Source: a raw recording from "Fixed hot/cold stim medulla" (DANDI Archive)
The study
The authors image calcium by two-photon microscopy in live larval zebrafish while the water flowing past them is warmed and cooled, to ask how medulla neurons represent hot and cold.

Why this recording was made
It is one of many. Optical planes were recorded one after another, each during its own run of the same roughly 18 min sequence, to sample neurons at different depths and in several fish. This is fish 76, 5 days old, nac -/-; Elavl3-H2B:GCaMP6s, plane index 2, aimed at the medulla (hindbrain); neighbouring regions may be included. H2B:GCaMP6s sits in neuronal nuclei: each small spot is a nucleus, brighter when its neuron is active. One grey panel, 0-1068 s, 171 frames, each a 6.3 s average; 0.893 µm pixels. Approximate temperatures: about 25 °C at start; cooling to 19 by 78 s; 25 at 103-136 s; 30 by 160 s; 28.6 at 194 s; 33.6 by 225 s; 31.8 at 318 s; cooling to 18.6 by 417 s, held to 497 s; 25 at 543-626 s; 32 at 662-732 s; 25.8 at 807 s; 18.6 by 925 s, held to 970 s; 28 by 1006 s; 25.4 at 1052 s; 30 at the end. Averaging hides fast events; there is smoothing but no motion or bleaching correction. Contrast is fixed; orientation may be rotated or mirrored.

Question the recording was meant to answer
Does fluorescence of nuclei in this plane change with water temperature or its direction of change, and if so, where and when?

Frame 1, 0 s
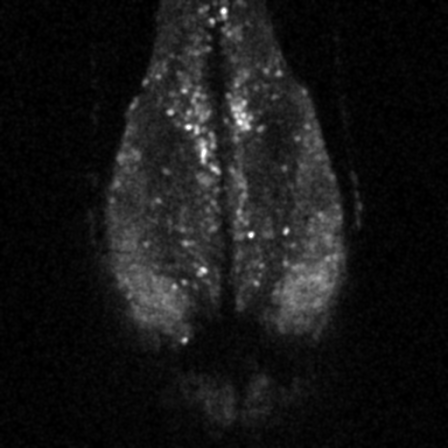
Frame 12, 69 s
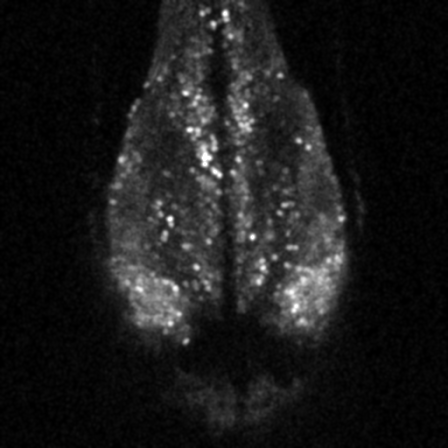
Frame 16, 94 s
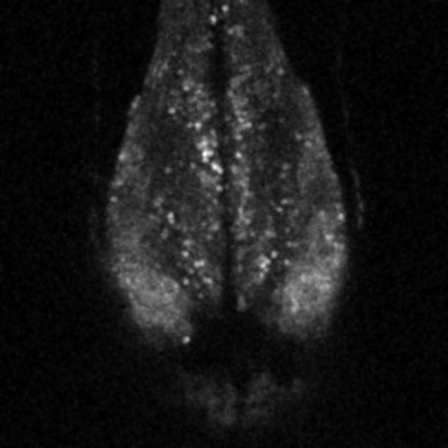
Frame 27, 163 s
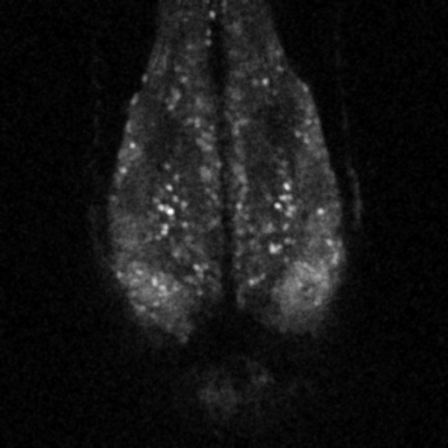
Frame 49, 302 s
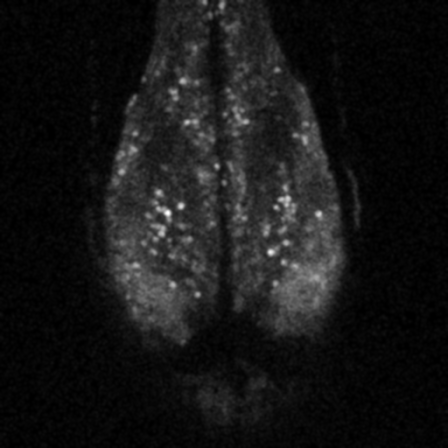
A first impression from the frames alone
Candidate neurons active at intermediate temperature and silent at both heat and deep cold. Seen: the more lateral nucleus is bright at 0-25 s (near 25 °C), faint by 57 s and gone at 69 s. It is dark in heat, bright at 352-377 s, lost by 408 s, and back at 578-635 s in the 25 °C hold. It goes dark again in heat, is bright at 779-854 s, weakens at 880-911 s, is dark in the last cold, and returns at 1049 s. The rostromedial nucleus appears near the same relative place at 0-25, 119-132, 352, 547-609 and 779-792 s. Both mostly mark about 22-28 °C, whether reached from above or below. The notes treated these as separate spontaneous, onset or focus events. Inference: they may be excited by mild temperatures and inhibited by both hot and cold pathways, or have a band-pass input; such cells could signal that no thermal correction is needed. The lateral nucleus is missing at 94-119 s, so history or focus also matters.

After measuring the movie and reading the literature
A hindbrain neuron brightest at mild temperatures
In one young zebrafish, one hindbrain nerve cell glowed most in mild water, about half as much in warm water and almost not at all in cold water, returning only some time after the cold ended; a second cell said to do the same did not, and slight shifts of the imaged depth are not fully excluded.

Of two named nuclei, one behaves as described in part, in one run of one fish. What speaks against it comes first. A model using only indicators of imaging depth predicts this cell nearly as well as temperature does (cross-validated R2 0.49 against 0.55; together 0.63), and its smallest contrast does not survive correction for searching 283 nuclei (p = 0.05-0.10). A pooled index is also weak. Tail movement was not recorded and the same cell was not found in another run.

After registration the lateral nucleus is one stable spot in mild epochs. It is bright at 0-50, 126-150, 340-385, 580-630, 779-860 and 1045-1062 s, and nearly dark on both long cold plateaus. In heat it is dimmed, not dark. Separated from a heat-active neighbour it reads 119-199 in mild water, 68-78 on hot plateaus and 20-22 in cold. Ten of ten mild-versus-extreme contrasts are positive, and its mean contrast is the largest of 283 nuclei, beyond every surrogate map.

The medial nucleus fails: six of ten contrasts, bright near 20 °C at 60-90 s, weak during slow cooling through 27-24 °C. The pair should be dropped.

History matters, but its time course is not settled. After cold the cell is still silent when water reaches 25 °C and climbs over the next 20-50 s. The first such gap, 94-119 s, has good texture match; 530-560 s is poorer and 995-1030 s is out of focus. A lingering cold term plus a heat term predicts held-out epochs, with decay preferring 100 s or more, the edge of the scan. Direction of change predicts nothing.

Depth shift alone does not easily explain a fall from 108 to 14 between 345-385 s and the cold plateau, since local texture at 425-458 s still matches at 0.89 and the next plane only at 0.31.

Similar nuclei: 5 of 283 here and 5 of 349 in plane 3, counts reached by 1.3% of shifts; none in planes 5 and 7; two other fish give 0 and 1 of 399, at chance. I claim nothing beyond this fish.

Averaging over 6.3 s cannot create minute-long plateaus; smoothing does mix neighbours, which fills the hot trough.

Seen: reduced signal in both cold and heat. Untested: inhibition, tonic drive, and any 'no correction needed' meaning. The record is silent and no source paper was found. The nearest paper opened describes mouse insular 'thermometer' neurons, which lose their response in deep cold but respond to warmth. A slow temperature staircase with volumetric imaging and tail tracking would decide it.

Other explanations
(1) Temperature-linked depth shift: about 20%. For: y shift spans 13.5 px; quadratic depth-proxy model cv 0.49; fine texture against mild frames falls to 0.64-0.89 in heat and cold, while mild frames among themselves give 0.80-0.94. Against: adding temperature raises cv to 0.63; linear depth only 0.05; proxies c2/c3 are themselves partly activity-dependent; cold 425-458 s against mild 345-385 s texture is 0.89 locally though the cell falls 108 to 14; the neighbouring plane gives 0.31; patch r = 0.05; the 94-119 s gap has good texture against most mild frames (0.81-0.89). Silences at 995-1030 s (local 0.41-0.63) and partly 530-560 s (0.62-0.82) are not safe, and the slow recovery after the second and third cold leans on them. (2) Spontaneous slow activity plus selection by eye: about 15%. For: min contrast family-wise p 0.05-0.10. Against: mean contrast rank 1 of 283, 10/10. (3) Swimming or arousal lower at extremes: about 15%, no tail data. (4) Direction-of-change cell: about 5%; active in steady 25 °C, cv -0.15. (5) Neighbour mixing: real, but it fills the hot trough.

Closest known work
PMC9946826 (opened), nearest: mouse insular cortex; about 5% of warm-responsive neurons are 'thermometer' cells answering small but not large cooling and reporting absolute temperature. Same: level coding with loss in deeper cold. Differs: warm-responsive, mouse cortex, brief steps. PMC10624821 (opened): fly neurons excited at onset of both heating and cooling, opposite sign and phasic. PMC4843090 (opened): insect review, cold, warm and warm-cold projection neurons. PMC7443704 (opened): no match for the searched words. PMC9831669 (abstract in search results only): mouse inhibitory dorsal horn neurons setting cold sensitivity. Left as new if real: a sustained hindbrain signal lower in both warm and cold, with memory of cold. Zebrafish heat-response papers were not read, so this rests on a limited search.

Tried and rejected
Pooled inverted-U index across nuclei: main 13/283 above 0.8, shift null mean 4.8, max 21; at the looser cut 0.5, 23 against 30.6 expected, so no excess. Cells active at both extremes are commoner: 14 in main, null 0.5. Same cell in plane 3: not found; heat-active cells lie there. Nucleus 286,261: not mild-tuned (U 0.21, p 0.24). Fixed 60 s decay: not identified; scan runs to its edge. Earlier draft put depth shift at about 10%; the depth-only model moved it to 20%. Projection, averaging and excerpting: single plane, no projection, whole run used; 6.3 s averaging hides fast events but cannot make minute-long plateaus; 1.3 px smoothing mixes neighbours; one frame near the cell saturated; contrast fixed.

